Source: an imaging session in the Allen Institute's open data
# Four beats a second: inhibition in the visual cortex of a mouse that has stopped working

For most of an hour, a mouse early in its training sat still before a pattern of stripes and ignored its task. Its visual cortex was far from steady. Inhibitory activity swelled and sank in a loose cycle of about four seconds, and in many of the troughs the inhibitory neurons pulsed together, three or four times, a quarter of a second apart. The hour held 437 clear bursts of this kind.

Most of the cells kept time with these bursts, but they did not share equally in them. Half became less active overall. A quarter became more active, and the strongest of those lay mostly in layer 1, just beneath the brain's surface. As a group, the same strong cells stayed active for tens of seconds almost every time the mouse gave up licking. Inhibitory activity in this resting cortex was repeatedly redistributed among cells and depths, while the population went on reporting what was on the screen.

## The circuit and the experiment

Cortical inhibitory neurons divide their work. Parvalbumin cells restrain the cell bodies of excitatory neurons, somatostatin cells restrain their dendrites, and VIP cells mainly inhibit other inhibitory cells. Layer 1 has its own mix of types, including neurogliaform cells, which spread slow inhibition over the dendritic tips where long-range inputs arrive. All of these respond to the animal's state as well as to what it sees.

In this Allen Institute experiment, a 143-day-old female mouse made the calcium indicator jGCaMP8s in inhibitory neurons of all classes. A two-photon microscope followed 822 cell bodies in primary visual cortex for 61 minutes, in eight planes 400 µm wide and 35 to 303 µm deep. Each plane was sampled 10.7 times a second. The two uppermost planes are taken to be layer 1. The mesh of labelled axons and dendrites between the cells, called neuropil, gave a pooled measure of inhibitory activity. Single-cell activity is given as ΔF/F, the percentage by which fluorescence exceeds its baseline, and differences in it as points.

A stationary grating stayed on the screen and turned by 90° about every nine seconds, 340 times in all. Licking promptly after a change earned water, and 31 changes brought a free drop regardless. The mouse earned water on only 22 of the other 309. It had some grasp of the rule: two to eight seconds after a previous lick, it answered 40% of changes, against 8% of comparable moments with no change. But it spent 42 minutes in pauses of more than 100 seconds without a lick. It never ran in a sustained way, and only rocked its wheel, mostly while licking.

## 1. Most inhibitory cells share a brief 4 Hz rhythm

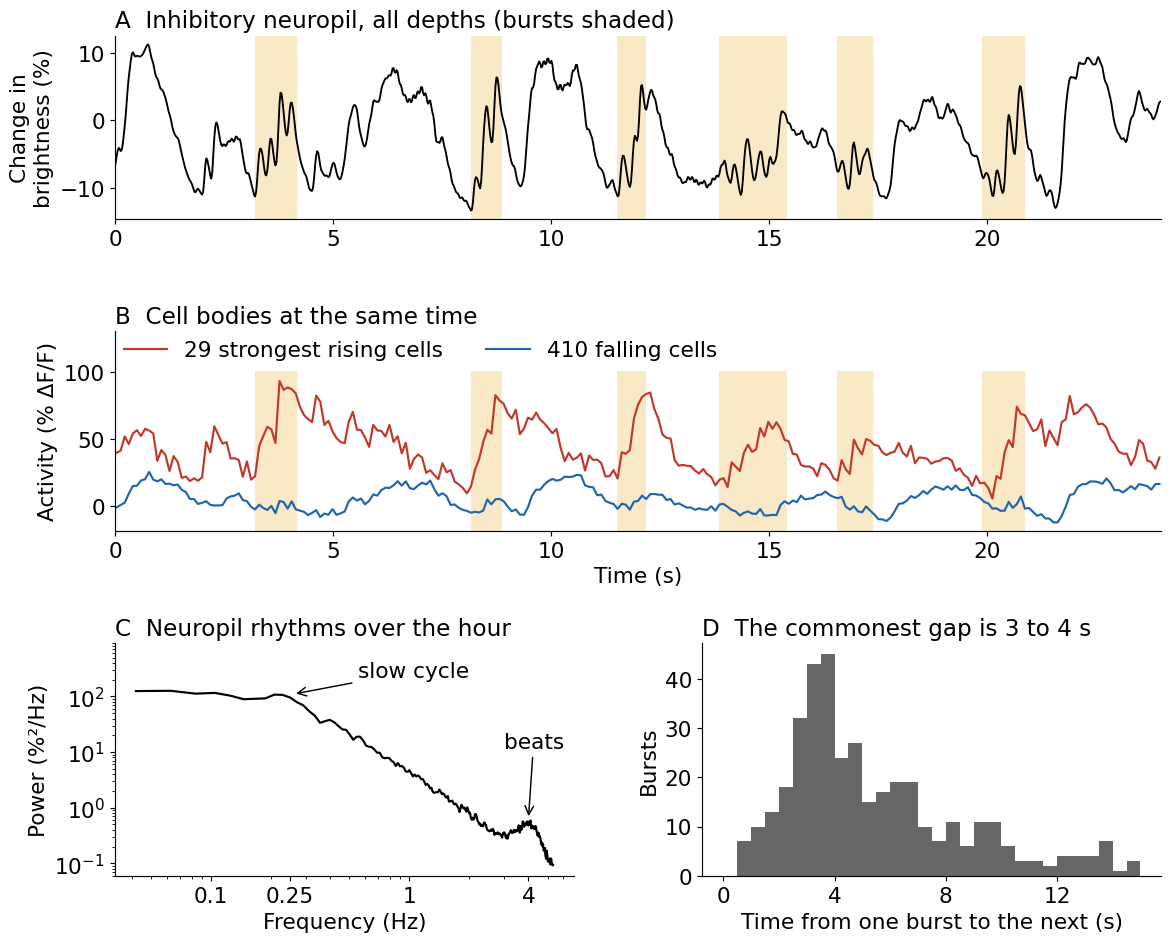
A burst here means at least three closely spaced beats in the neuropil signal (A and B show a stretch rich in them). Bursts had up to eight beats, and 78% had three or four. Beats came 250 ms apart, with a standard deviation of 31 ms, and the typical burst lasted 0.95 s. Bursts filled 12% of the hour. They began 7.9 times a minute while the mouse was still and 2.6 times a minute around licks and wheel movements. Their number depends on how small a beat is allowed to count, but the 4 Hz peak stands out in the spectrum of the whole recording (C).

Of the 822 cells, 718 (87%) followed the beats, typically with a ripple of about 3% ΔF/F. They were nearly simultaneous: the average timing differed by no more than about 20 ms between depths.

Breathing can shake the brain at a similar rate, but shaking should brighten some cells and dim others. Over 99% of the following cells brightened on the beat. Each also had its own ripple size, which it kept between the earlier and later bursts (correlation 0.94), unlike a uniform flicker. Stray light from the neuropil may contribute, yet 65% of all cells still followed the beat with that light subtracted in full.

The bursts closely resemble a known rhythm. Electrodes in the visual cortex of awake, immobile mice record frequent episodes at 3–6 Hz, strongest in layer 4 and proposed as a counterpart of the primate alpha rhythm (Senzai and colleagues, 2019). Other work ties this rhythm to the loop between cortex and visual thalamus (Nestvogel and McCormick, 2022). Rhythmic thalamic volleys are therefore the likely source of the beats, although the thalamus was not recorded here.

## 2. Bursts begin on the downswing of a four-second cycle

The bursts were spaced out. Only 7% of the gaps from one onset to the next were shorter than two seconds. The commonest gap was three to four seconds, though half exceeded five (D above). During stillness, the mean activity of the cell bodies had a matching, broad spectral peak near 0.25 Hz. This slow cycle was loose, fading within a turn or two. It remained when the average response to grating changes was removed, so the stimulus schedule did not create it.

A burst usually followed a fall in activity. Mean ΔF/F stood at 18% about 1.4 s before the first beat and had dropped to 11% just before it. This drop preceded 78% of bursts and was reliable in 727 cells (88%). A quarter of bursts followed a twitch of the wheel, about as many as chance would give, and these had the largest drop, 11 points. The others still had a drop of 5 points.

A plausible mechanism is a brief surge of arousal followed by its withdrawal. Thalamic neurons are known to switch to burst firing when they lose depolarising input, because hyperpolarisation readies their low-threshold calcium channels. The fall in cortical activity could mark that loss of drive. What sets the four-second spacing is unknown.

## 3. A quarter of the cells rise in bursts, most strongly in layer 1

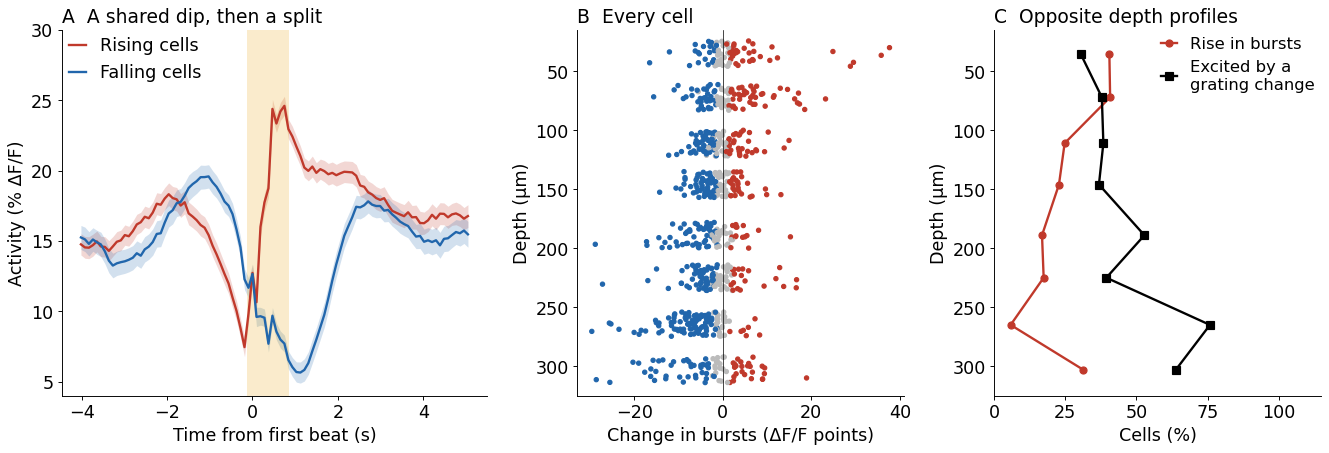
After the shared dip, the cells parted ways (A). Compared with the surrounding quiet time, 198 cells (24%) were more active late in a burst and 410 (50%) were less active. These will be called rising and falling cells. In troughs of the slow cycle that held no burst, both groups sank alike, by about 6 points, so it is the rise that is particular to bursts.

The falling cells reached their minimum about a second after the first beat, and needed more than another second to recover. Most of them (81%) still followed the beats, so a cell could keep time with the rhythm while losing activity overall. Their ripple was the weaker, however: with neuropil light subtracted in full, it remained in 52% of falling cells and 88% of rising cells.

Rising or falling was a stable property of each cell. Burst responses in the earlier and later halves of the bursts correlated at 0.94, and every cell classed from alternate bursts kept its sign in the remaining ones. Randomly shifted burst times picked out at most one cell. The neuropil around rising cells showed no net rise, so their signal was their own. Still, the two groups are the ends of a continuum, with typical changes of only 4 to 5 points (B).

Depth mattered (C). Rising cells made up 41% of layer 1, 17% at around 200 µm and 6% at 265 µm, where 73% of cells fell. Twenty-nine cells rose by more than 10 points, the strongest by nearly 40, climbing beat by beat. Eighteen of these 29 lay in layer 1, which held only 22% of all cells. The deepest plane broke the trend, with 31% rising cells. That could reflect the approach of layer 4 and its thalamic input, but it rests on one plane.

Molecular work suggests candidates. Bugeon and colleagues (2022) found that parvalbumin basket cells, one neurogliaform subtype and a putative layer 1 VIP type are most active in oscillating states, whereas most VIP cells and putative Martinotti somatostatin cells prefer running. Their imaging was too slow to establish the oscillation's frequency. No cell's type was identified here, but a reasonable guess is that the superficial rising cells include neurogliaform cells and that the deep ones include basket cells. That need not mean more inhibition on the dendritic tips of excitatory neurons. Layer 1 neuropil did not brighten overall in bursts, and in the molecular study the subtypes that favoured oscillation kept less of their axon in layer 1.

## 4. Movement lifts most cells, but near the surface it favours the falling ones

One might expect cells that favour a resting rhythm to fall silent when the animal stirs. They mostly did not. Licking and wheel movement doubled mean activity, from 15% to 31% ΔF/F. In all, 690 cells (84%) were reliably more active and only 21 (3%) less so. The excited majority included 75% of the rising cells and 85% of the falling cells.

Because the movement signal was so widely shared, 30 random cells distinguished moving from still periods with 81% accuracy, where chance is 50%, and 100 cells did little better. Activity was dense even at rest: 85% of cell pairs were positively correlated, with a median of 0.15, or 0.10 with neuropil light subtracted in full. Over the whole hour, the most active tenth of the cells at any moment carried only 39% of the signal. On this background the median cell produced 2.7 large calcium transients a minute, each about 1.5 s wide and 80 points high, probably reflecting many spikes.

The size of the lift was not shared equally. In each of the four planes above 150 µm, the more a cell gained in bursts, the less it gained from movement. The rank correlation was −0.33 across these planes and −0.42 in layer 1. There, movement raised the falling cells by 24 points, the rising cells by 10 and the strongest rising cells by only 5. Below 150 µm this trade-off was absent (+0.14), and across all depths together it was hidden (−0.05).

The superficial cells therefore fit the picture of Bugeon and colleagues, in which subtypes line up along one axis from running to oscillation, whereas the deeper cells showed no such order. The comparison is imperfect, because this mouse fidgeted and drank instead of running. One explanation is that general arousal lifts nearly every cell, while near the surface the types most sensitive to it differ from those that the rhythm recruits.

## 5. A new grating postpones bursts, then promotes them

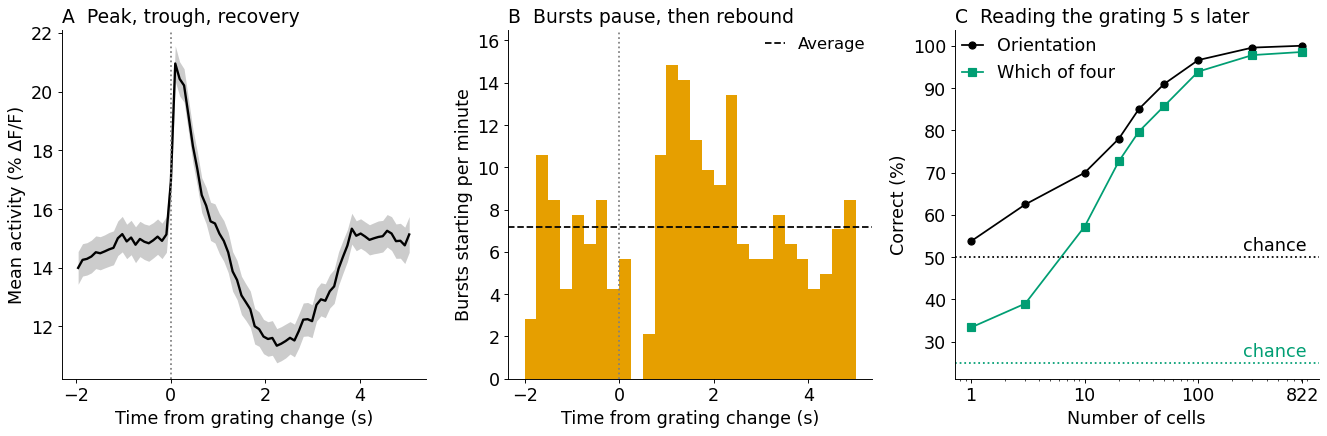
A grating change raised mean activity by 6 points within about 0.1 s. With the mouse still, it excited 47% of cells and suppressed 9%. This response favoured the deeper cells: 71% were excited in the two deepest planes, against 35% in layer 1.

On these still trials, the population then went through something like one turn of its slow cycle. Activity fell 3.6 points below its starting level at 2.2 s and recovered by about 4 s (A), although the new grating stayed on throughout.

Bursts paused during the peak and gathered on the downswing (B). Only 11 began in the first 0.75 s after a change, where 31 were expected by chance. Between 1 and 2.5 s, 103 began where 61 were expected. Both effects held on trials without licking or wheel movement. The push was modest. Half of the excess only made up for the pause, leaving about one extra burst for every fifteen changes, so most bursts arose on their own.

Visual stimuli are known to evoke oscillations in this range (Einstein and colleagues, 2017), and familiar stimuli can trigger tightly timed ones (Kissinger and colleagues, 2018). Here the bursts came late and at variable times. This fits the mechanism proposed above: fresh visual drive would hold the rhythm off, and the fading of that drive would release it.

## 6. The grating stays legible through bursts and disengagement

Long after the onset response had gone, the cells still carried the stimulus. Between three and six seconds after a change, 72% of them distinguished among the four gratings. Most did so weakly, with grating identity explaining a median of 7% of a cell's variation from trial to trial. It explained over 20% in 126 cells, which included 21% of the falling cells but only 7% of the rising ones.

Weak signals added up (C above). From half a second of activity five seconds after a change, on trials not used to train the readout, 10 random cells gave the orientation 70% of the time, 50 cells 91% and the whole population 100%. One hundred cells identified which of the four gratings was present 94% of the time. That means separating gratings 180° apart, which have the same orientation and presumably differ only in where the light and dark bars fall. The cells probably inherit this sensitivity to local pattern from nearby excitatory neurons.

Bursts blurred the message without erasing it. Moment by moment, the whole population identified the grating 98% of the time outside bursts and 97% inside them. Lingering calcium flatters these figures. With the indicator's slow decay removed, accuracy fell from 91% outside bursts to 81% inside, still far above the chance level of 25%.

Nor did the signal vanish when the mouse stopped answering. The first 0.2 s of the response averaged 8.3 points on hits, 7.0 on misses during spells of licking, and 5.5 on the 245 changes that came more than 15 s after a lick. The mouse answered none of those 245. Disengagement left about two thirds of the inhibitory response in place, so the ignored changes still reached this cortex. The extra third on hits could reflect stronger visual drive or preparation to lick.

## 7. The end of licking leaves a minute-long aftermath

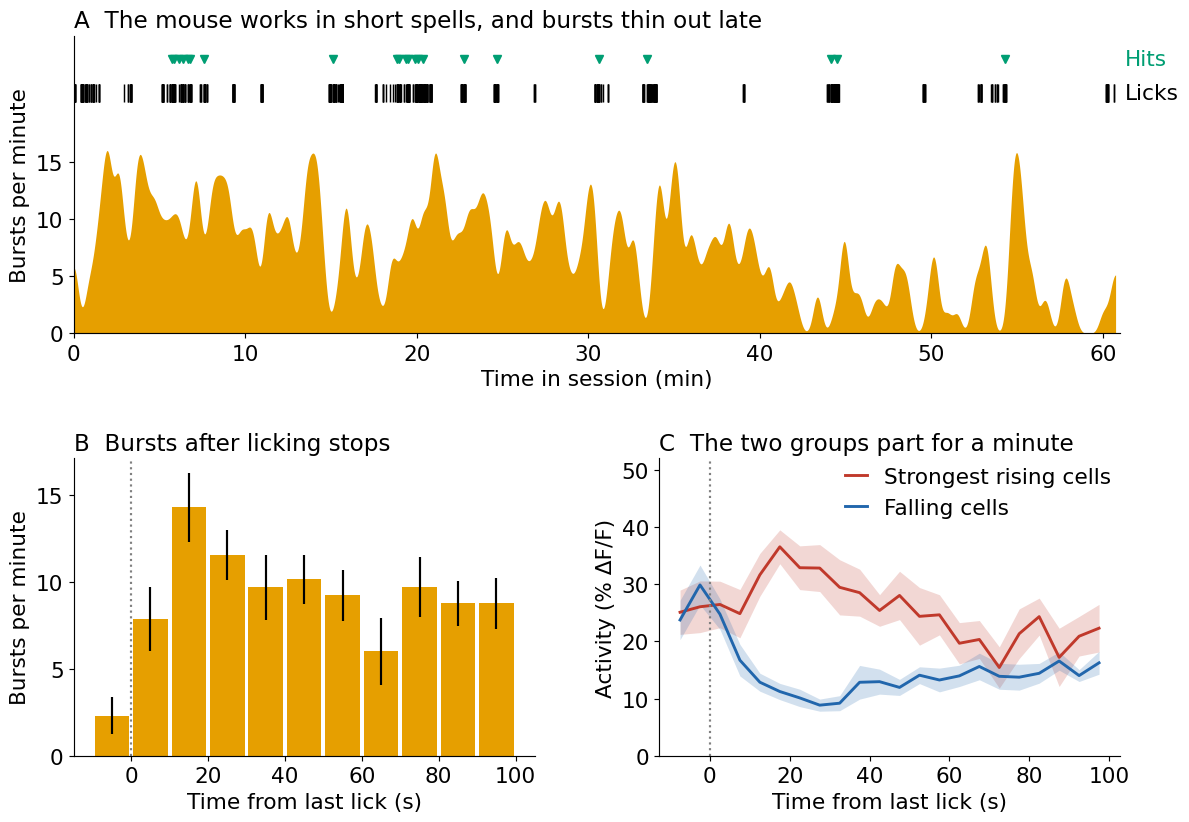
If bursts simply measured idleness, they should have multiplied as the mouse lost interest. Instead they thinned out (A). Their rate during stillness fell from 11.1 a minute in the first third of the session to 9.4 in the second and 3.8 in the last. The signal was not fading: cell brightness changed by about 1%, and the response to grating changes stayed near 6 points. The loss came deep in the pauses. More than 100 s after a lick, the rate fell from 11 a minute in the first third to 2 in the last, whereas 10 to 40 s after a lick it stayed between 11 and 14.

On 13 occasions the mouse stopped licking for more than 100 s. The rate peaked at 14 a minute 10 to 20 s after the last lick (B). It averaged 11.8 between 10 and 40 s, and 9.1 between 70 and 100 s, a modest difference seen in 7 of the 13 pauses.

The cells showed this aftermath more clearly than the burst count did (C). The 29 strongest rising cells averaged 31% ΔF/F in the earlier window and 20% in the later one, with the same ordering in 12 of the 13 pauses. The falling cells did the reverse, sinking to about 10% before recovering to 15%. The neuropil around the rising cells showed no such elevation. About half of the elevation remained, less consistently, when the bursts and the two seconds after each were left out, so these cells may mark a lasting state as well as its individual events.

Every one of the 13 spells of licking either brought water or began with a free drop waiting, so the aftermath could follow from drinking as well as from moving. A fair guess is that bursts and their layer 1 cells belong to an intermediate level of arousal, through which the cortex passes as it winds down. Late in the hour the mouse may have sunk below that level into drowsiness, although mean activity at rest rose slightly, from 13% to 16%. No pupil or sleep measurements were available to test this.

## What this session adds

The rhythm itself is known, as is the fact that inhibitory types differ in the states they prefer. This recording puts those facts on a timescale, cell by cell: beats a quarter of a second apart, bursts recurring most often after three to four seconds, and an aftermath of about a minute. The strongest rising cells, concentrated in layer 1, stood out in both the bursts and the aftermath, and gained comparatively little from movement. All of this comes from one patch of cortex in one poorly engaged mouse, and it cannot show whether learning changes the pattern. It does show that moments in which the mouse neither licked nor moved its wheel could hold quite different distributions of inhibitory activity.

